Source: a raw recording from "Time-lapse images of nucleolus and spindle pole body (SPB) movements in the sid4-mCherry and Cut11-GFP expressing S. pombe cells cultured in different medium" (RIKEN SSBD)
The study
Live Schizosaccharomyces pombe were grown in five media (YEA with 3% glucose, used here as reference; YEA with 0.04% glucose; YEA with 3% glucose plus NH4Cl; EMM; EMMG) and filmed to study how nutrients affect movements in the nucleus. Each medium was imaged on a single day.

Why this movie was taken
It is one of several fields recorded in YEA, 3% glucose plus NH4Cl (dose unknown), and was not selected for what it shows. Grey is Cut11-GFP (488 nm), marking the nuclear envelope. There is no red channel, so the nucleolus and spindle pole body named in the archive title have no marker of their own. Cell bodies show only as faint background. Spinning-disk confocal; each frame is a maximum projection of 41 planes 0.2 µm apart, lightly smoothed, so envelopes can look like mottled discs rather than rings and depth is lost. Single panel, 512 x 512 px, 0.16 µm per pixel. 60 frames, 30 s apart, 0.5 to 30.0 min after acquisition began. Seven wholly black frames are missing files, not events. Contrast is fixed; bleaching and drift are not corrected. No stimulus during imaging is recorded; temperature and time in the medium are unknown.

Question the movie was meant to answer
How do the labelled nuclear envelopes behave over 30 min in this medium, in position, shape and brightness, and do nuclei in the field differ from one another?

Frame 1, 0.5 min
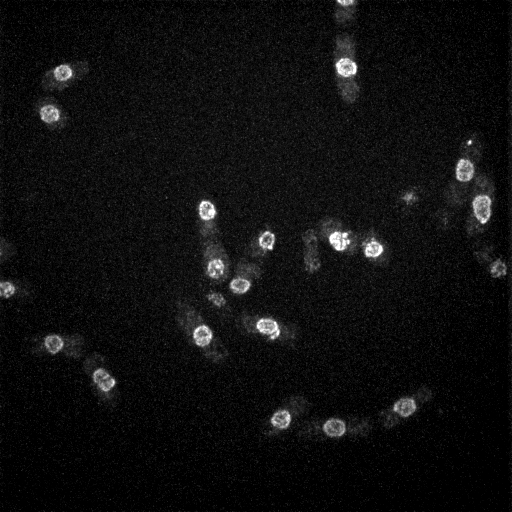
Each fission yeast cell keeps its genome in one nucleus, bounded by a double membrane studded with nuclear pores. Cut11 is a membrane nucleoporin, so Cut11-GFP mainly reports pore-bearing envelope; in other work it also concentrates at the spindle pole bodies from prophase to mid-anaphase [PMC5981266]. That mitosis is closed: the envelope stays intact while an internal spindle stretches it into a dumbbell and then two nuclei. In interphase, microtubule bundles attached to the envelope push against the cell ends, holding the nucleus near mid-cell and gently deforming it. The movie asks how steady this balance is in ammonium-supplemented rich medium.

Most cells here are probably in interphase, with one compact nucleus roughly 3 to 4 µm across. One nucleus at the right is the exception: it is already stretched to about 4.5 to 5 µm along its cell, with a Cut11-bright tip that may be a spindle pole body, so it is probably dividing. Cut11 is patchy over these envelopes, fitting uneven pore density, though projection overlays top and bottom surfaces.

The other nuclei also differ. One central nucleus carries a bright tail, a neighbour to its upper right is packed with Cut11 clumps, and one at lower left looks two-lobed, from either a fold or early division. These clumps may be pore clusters or membrane overgrowth. One cell has a bright dot apart from its nucleus, and a few dim cells lack a clear envelope, so they may be outside the imaged depth, unhealthy or weakly expressing.

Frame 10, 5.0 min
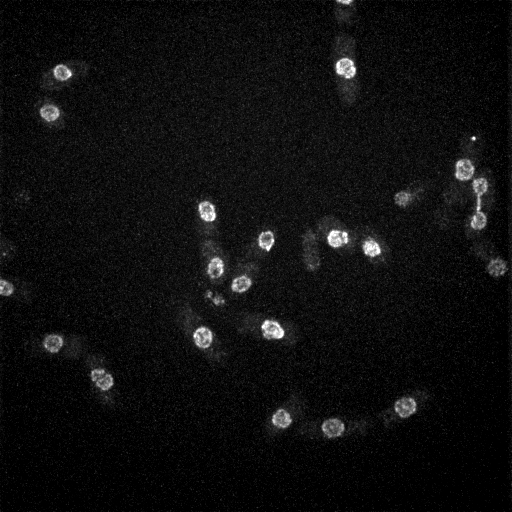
One nucleus, at the right, goes through anaphase B of closed mitosis. Its envelope lengthens along the cell axis, pinches in the middle by about 2 min, forms two touching lobes by 3.5 min, and by 5 min becomes two small nuclei about 5.5 µm apart, joined by a thin Cut11-positive bridge. The unlabelled spindle inside is probably pushing the poles apart as its midzone microtubules slide, drawing the envelope between them into a narrow tube. The unbroken bridge shows that the daughters have not visibly separated.

The two-lobed nucleus at lower left loses and regains its cleft without lengthening, which favours a fold over ongoing division. The central nucleus loses its distinct tail, perhaps as the membrane folds back onto the envelope, whereas the heavily clumped neighbour keeps its Cut11 clusters. Most other nuclei hold position, consistent with interphase.

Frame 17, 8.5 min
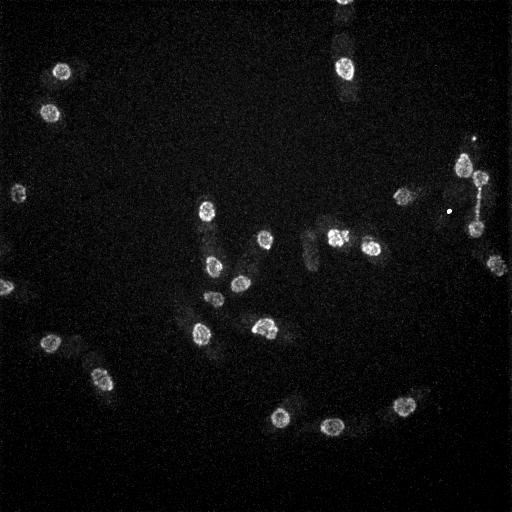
The dividing nucleus at the right is still in anaphase B. Its two daughters move from about 5.5 to 8 µm apart, roughly 0.7 µm/min, a pace fitting continued sliding in the unlabelled spindle. The Cut11 bridge stretches without an evident gap and looks beaded by 8.5 min, perhaps from pore clusters, so abscission is not yet visible.

The central nucleus, rounded at 6 to 6.5 min, shifts about 1 µm along its cell and by 7.5 min extends a broad lobe toward the cell end opposite its earlier bulge. Microtubule pushing on a slack envelope could explain this reversal; neither is labelled. The nucleus beside the dividing pair becomes pear-shaped by 8.5 min, while the lower-left nucleus keeps its length, again arguing against division.

A nucleus emerges in a dim cell at the far left, and the fragments near the centre become a fuller envelope. Both probably entered the imaged depth, so dimness need not mean poor health or weak expression.

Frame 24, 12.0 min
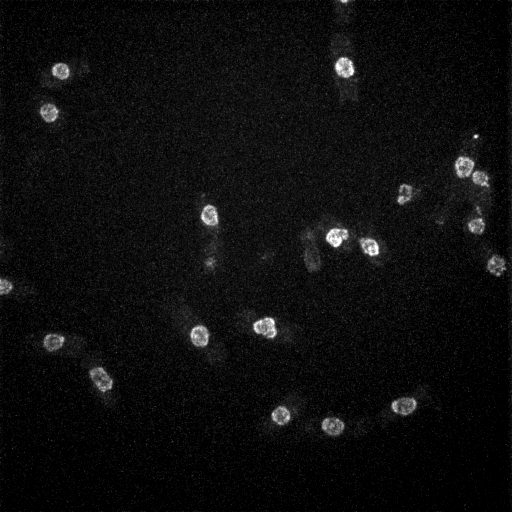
The dividing nucleus at the right now resolves into two separate envelopes. Its beaded Cut11 bridge already has a mid-bridge gap at 9 min, which widens by 9.5 min, and the rest shortens to stubs on each daughter by 10.5 to 11 min. At 12 min a small hooked spur remains on the upper daughter and a faint strand on the lower one. In other fission yeast work, pores are dismantled in the bridge's middle first; this triggers local opening of the envelope, which in turn triggers spindle disassembly [PMC11148042], so Cut11 loss may slightly precede membrane separation. The daughters end about 7.5 µm apart, no farther than at 8.5 min, so elongation has stopped, probably as the spindle breaks down.

Interphase envelopes remain pliable: the central nucleus and the pear-shaped one round up by 9 min, but the central one is lobed again at 12 min, and the nucleus left of the dividing pair becomes deeply notched.

The far-left nucleus disappears by 11 min and four clustered central nuclei fade almost completely by 12 min, probably because those cells left the imaged depth; envelope breakdown is not implied.

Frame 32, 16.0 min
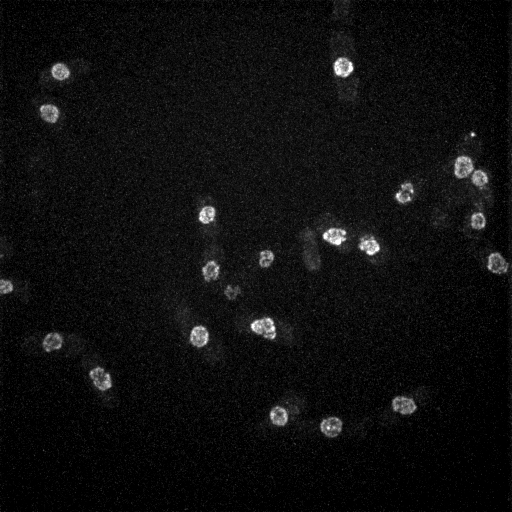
A new mitosis is probably beginning in the lower-central nucleus at the bottom of the field. Its Cut11 gathers into a bright spot by about 14.5 min, and at 16 min two foci lie about 1 µm apart on a nucleus still round and 4 µm across. Cut11 is recruited to spindle pole bodies in prophase [PMC5981266], so a pair of separating poles is the likeliest reading, though pore clusters are not yet excluded.

The post-mitotic cell at the right is settling its two nuclei. Bridge remnants persist on both daughters to 15 min, a spur on the upper and a small strand or dot by the lower, and are almost gone by 16 min, probably absorbed into the envelopes. The gap between daughters fluctuates between 6.6 and 7.2 µm, averaging slightly less than the 7.5 µm at 12 min. With the spindle probably gone, re-forming cytoplasmic microtubules may be recentring them weakly.

Three faded central nuclei return in sequence: two grow from patches into envelopes by 14 min, and a third is still partial at 16 min. They reappear a few µm from their old places, which supports cell movement through the imaged depth, not envelope breakdown.

The central nucleus rounds up by 13.5 min and is lobed again at 16 min, so its envelope deforms reversibly and probably has slack membrane. The notched nucleus left of the daughters and the lower-left one stay indented without lengthening.

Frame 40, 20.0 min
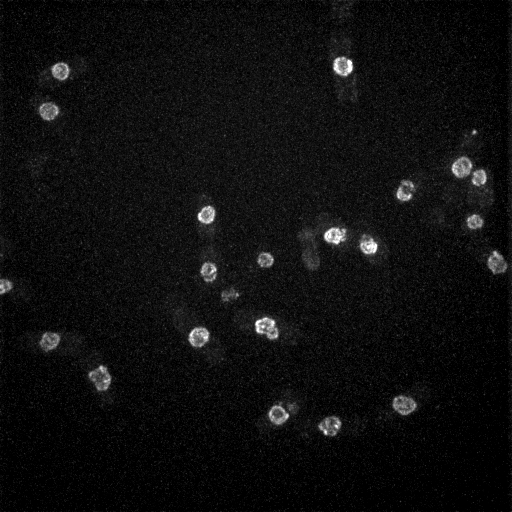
The lower-central nucleus is separating its spindle poles. Its two Cut11 foci move apart from about 1 µm at 16 to 16.5 min to 1.8 µm at 18.5 min and 2 µm at 20 min, both about 2.5 times brighter than the rest of the envelope, while the nucleus stays about 4 µm long. This paired, steady movement fits spindle pole bodies on a growing prophase spindle, which in other work reaches roughly 2 µm and then holds its length [PMC4631777]; randomly shifting pore clusters would not be expected to do so. The spindle itself is unlabelled. At the right edge of the field, another nucleus raises a small Cut11-rich bump on its envelope at 20 min, too new to interpret.

Elsewhere interphase envelopes remodel locally. The central nucleus is compact at 16.5 min, carries a small bleb at one side by 18 min, and by 20 min has a lobe about 2 µm wide joined at a narrow waist. The lobe has its own Cut11-rich rim and the nucleus does not steadily lengthen, which fits a bulge of slack envelope better than anaphase. Microtubule pushing or excess membrane could produce it; the movie cannot separate them.

The lower-left nucleus changes from two-lobed to angular, and the nucleus left of the daughters stays notched. The daughters stay about 7 µm apart, so any recentring has paused. One clustered central nucleus remains faint and fragmentary, probably still at the edge of the imaged depth.

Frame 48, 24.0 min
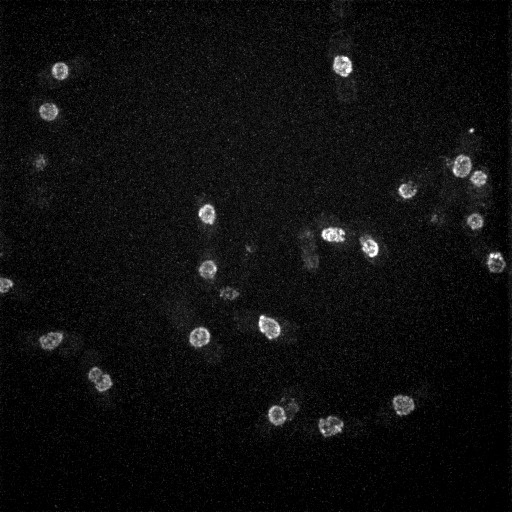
Two nuclei are now in the early, pre-elongation stage of mitosis. In the bottom nucleus the paired Cut11 foci stay about 2 to 2.5 µm apart from 20.5 to 24 min while the envelope turns angular but remains near 4.5 µm long; a steady gap before elongation fits spindle poles on a metaphase-length spindle. At the right edge, another nucleus concentrates Cut11 at one spot on its envelope from 20.5 min, about three times brighter than the rest. The spot splits into two by 22.5 min, with the outermost foci about 1.9 µm apart by 24 min, a third between them. This is probably the same pole separation; the extra focus is unexplained. The top nucleus shows a fainter pair of rim foci, moving from about 1.2 to 1.8 µm apart, possibly another early mitosis.

The central nucleus draws its lobe back in by 21.5 min, turns angular at 22 min, and is a smooth oval by 24 min with a Cut11-bright tip at the end opposite the lost lobe. It stays about 4.5 µm long, so this is reshaping, not anaphase; microtubule pushing is a plausible but unlabelled cause.

The lower-left nucleus pinches again into two rounded lobes by 22.5 min, yet also stays near 4.5 µm, so a recurring fold or waist remains likelier. The notched nucleus left of the daughters rounds up by 22.5 to 24 min.

The daughters hold at about 7 µm. One clustered central nucleus vanishes by 21.5 min, leaving a small displaced patch, while a faint nucleus appears a few µm from where the far-left one was lost, possibly the same one; both probably reflect cells tilting or moving through the imaged depth.

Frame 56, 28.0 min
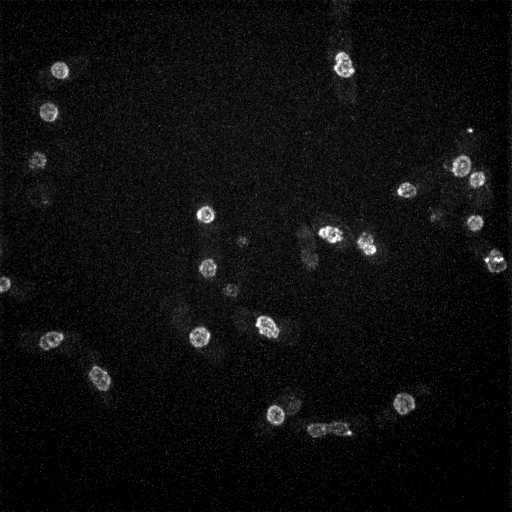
The bottom nucleus passes from metaphase into anaphase of closed mitosis. At 24.5 min the paired Cut11 foci, held about 2 µm apart until now, begin to move out: 2.6 µm at 24.5 min, 3.5 µm at 25 min and 4.8 µm at 26 min, at opposite corners of an envelope drawn out from about 4.5 to 6 µm. The poles leading the corners outward support the reading that these foci are spindle pole bodies pushed apart by an unlabelled spindle inside a continuous envelope. By 28 min the nucleus is a two-lobed dumbbell about 7.5 µm long, a net lengthening of 0.8 µm/min that resembles the first division. One tip keeps its bright focus, whereas the other loses its own by about 27 min.

The right-edge nucleus holds its outer foci about 2 µm apart without lengthening, as expected before anaphase, still with an extra focus between them. The top nucleus's two fainter foci spread from about 1.8 to 2.4 µm by 27 min as it lengthens slightly along the cell and becomes lobed, so it is probably also in early mitosis.

The central nucleus pushes out a knobbly lobe at 24.5 to 25.5 min and largely withdraws it by 28 min. The lower-left one loses its waist without lengthening, again supporting a fold. The clumped nucleus's neighbour becomes lobed, but remains short. The earlier daughters stay about 7 µm apart.

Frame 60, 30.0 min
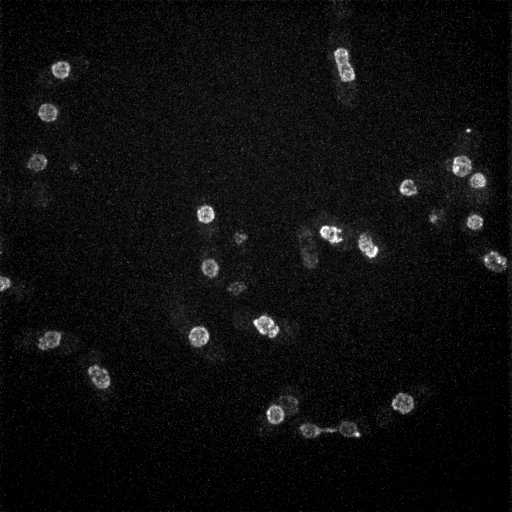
The bottom nucleus is now in full anaphase B. The dumbbell's lobes move from about 3.5 to 6.4 µm apart, roughly 1.4 µm/min, as its neck draws into a thin, continuous Cut11-positive bridge. The unlabelled spindle is probably still sliding inside, with no abscission visible. One outer tip keeps a Cut11 focus more than twice as bright as its envelope, while the opposite tip has none; Cut11 normally leaves the poles around mid-anaphase [PMC5981266], so one pole may be losing it later than the other.

The top nucleus has entered anaphase. From 28.5 min it straightens along its cell axis and lengthens from about 4.3 to 5.8 µm, drawn out evenly along the cell like the first dividing nucleus early on, but the movie ends before its lobes separate.

The right-edge nucleus stays compact, its outer Cut11 foci still about 2 µm apart across the nucleus, so it is probably held before anaphase. The nucleus beside the first daughters gains a bright Cut11 patch from 29 min, too late to tell whether another mitosis is starting.

The central nucleus again forms a small lobe without net lengthening, fitting slack envelope. The first daughters remain about 6.5 to 7 µm apart, so nuclei before, during and after anaphase coexist with apparently interphase ones at the end.

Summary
Each fission yeast cell keeps its genome within a pore-studded envelope, reported by Cut11-GFP. In mitosis this envelope does not disperse: an internal spindle, unlabelled here, probably stretches it into two nuclei. The right-hand nucleus, already elongated at 0.5 min, formed two lobes by 3.5 min. Its daughters were about 8 µm apart at 8.5 min, joined by a thin bridge that lost Cut11 mid-length at 9 min. The bridge stubs were almost gone by 16 min. The daughters settled about 7 µm apart, perhaps held by re-forming cytoplasmic microtubules. Mitosis in the bottom nucleus showed first as two Cut11 foci, probably spindle poles, about 1 µm apart at 16 min; they held near 2 µm from 20 to 24 min, the nucleus lengthened from 24.5 min, and it was in anaphase B, still bridged, at 30 min. The top nucleus lengthened slowly from about 26 min and quickly from 28.5 min. A right-edge nucleus gained similar foci from 20.5 min and held them about 2 µm apart to the end. Most other nuclei stayed near their starting positions; several lobed and rounded up repeatedly without dividing, fitting slack envelope under fluctuating force. Nuclei that faded and returned probably moved through the imaged depth.

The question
The movie answers this partly. Most non-dividing nuclei held position within 1 to 2 µm, some staying rounded while others, especially the central and lower-left nuclei, changed shape reversibly (8.5, 16, 24 and 30 min). Dividing nuclei differed clearly: compare the right-hand nucleus at 0.5, 8.5 and 16 min, the bottom nucleus at 16, 20, 26 and 30 min, and the right-edge nucleus at 19 and 28 min. Cut11 was also uneven, with one persistently clumped nucleus. Brightness is the weakest part of the answer: most well-focused nuclei dimmed by 3 to 30%, but bleaching and depth changes mimic loss of Cut11. Projection also hides tilt, so distances are minimum values. A single field without a reference cannot attribute any behaviour to ammonium.

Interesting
1. The central nucleus repeatedly forms and withdraws lobes, while some others stay round. Excess membrane or stronger microtubule pushing could explain this. I am confident of the shape changes, not the cause. Imaging tubulin alongside Cut11, then depolymerising microtubules, would separate the two.

2. Cut11 foci announce mitosis before the nucleus lengthens. In the bottom nucleus the pair separates about 8 min before elongation and then leads its corners outward; from about 27 min only one tip stays bright. This fits Cut11 at spindle poles from prophase to mid-anaphase [PMC5981266], lost earlier from one pole. Confidence is high for the paired foci, moderate for their identity and for unequal loss; the right-edge nucleus has an unexplained third focus. A spindle pole marker such as Sid4, with tubulin, would test it.

3. One nucleus keeps Cut11 clumps for 30 min, and a bright dot persists apart from the nucleus in a right-hand cell. These could be clustered pores, membrane overgrowth or Cut11 aggregates. Their persistence is clear; their identity is not. Co-imaging other nucleoporins and a luminal ER marker, or correlative electron microscopy, would distinguish these.

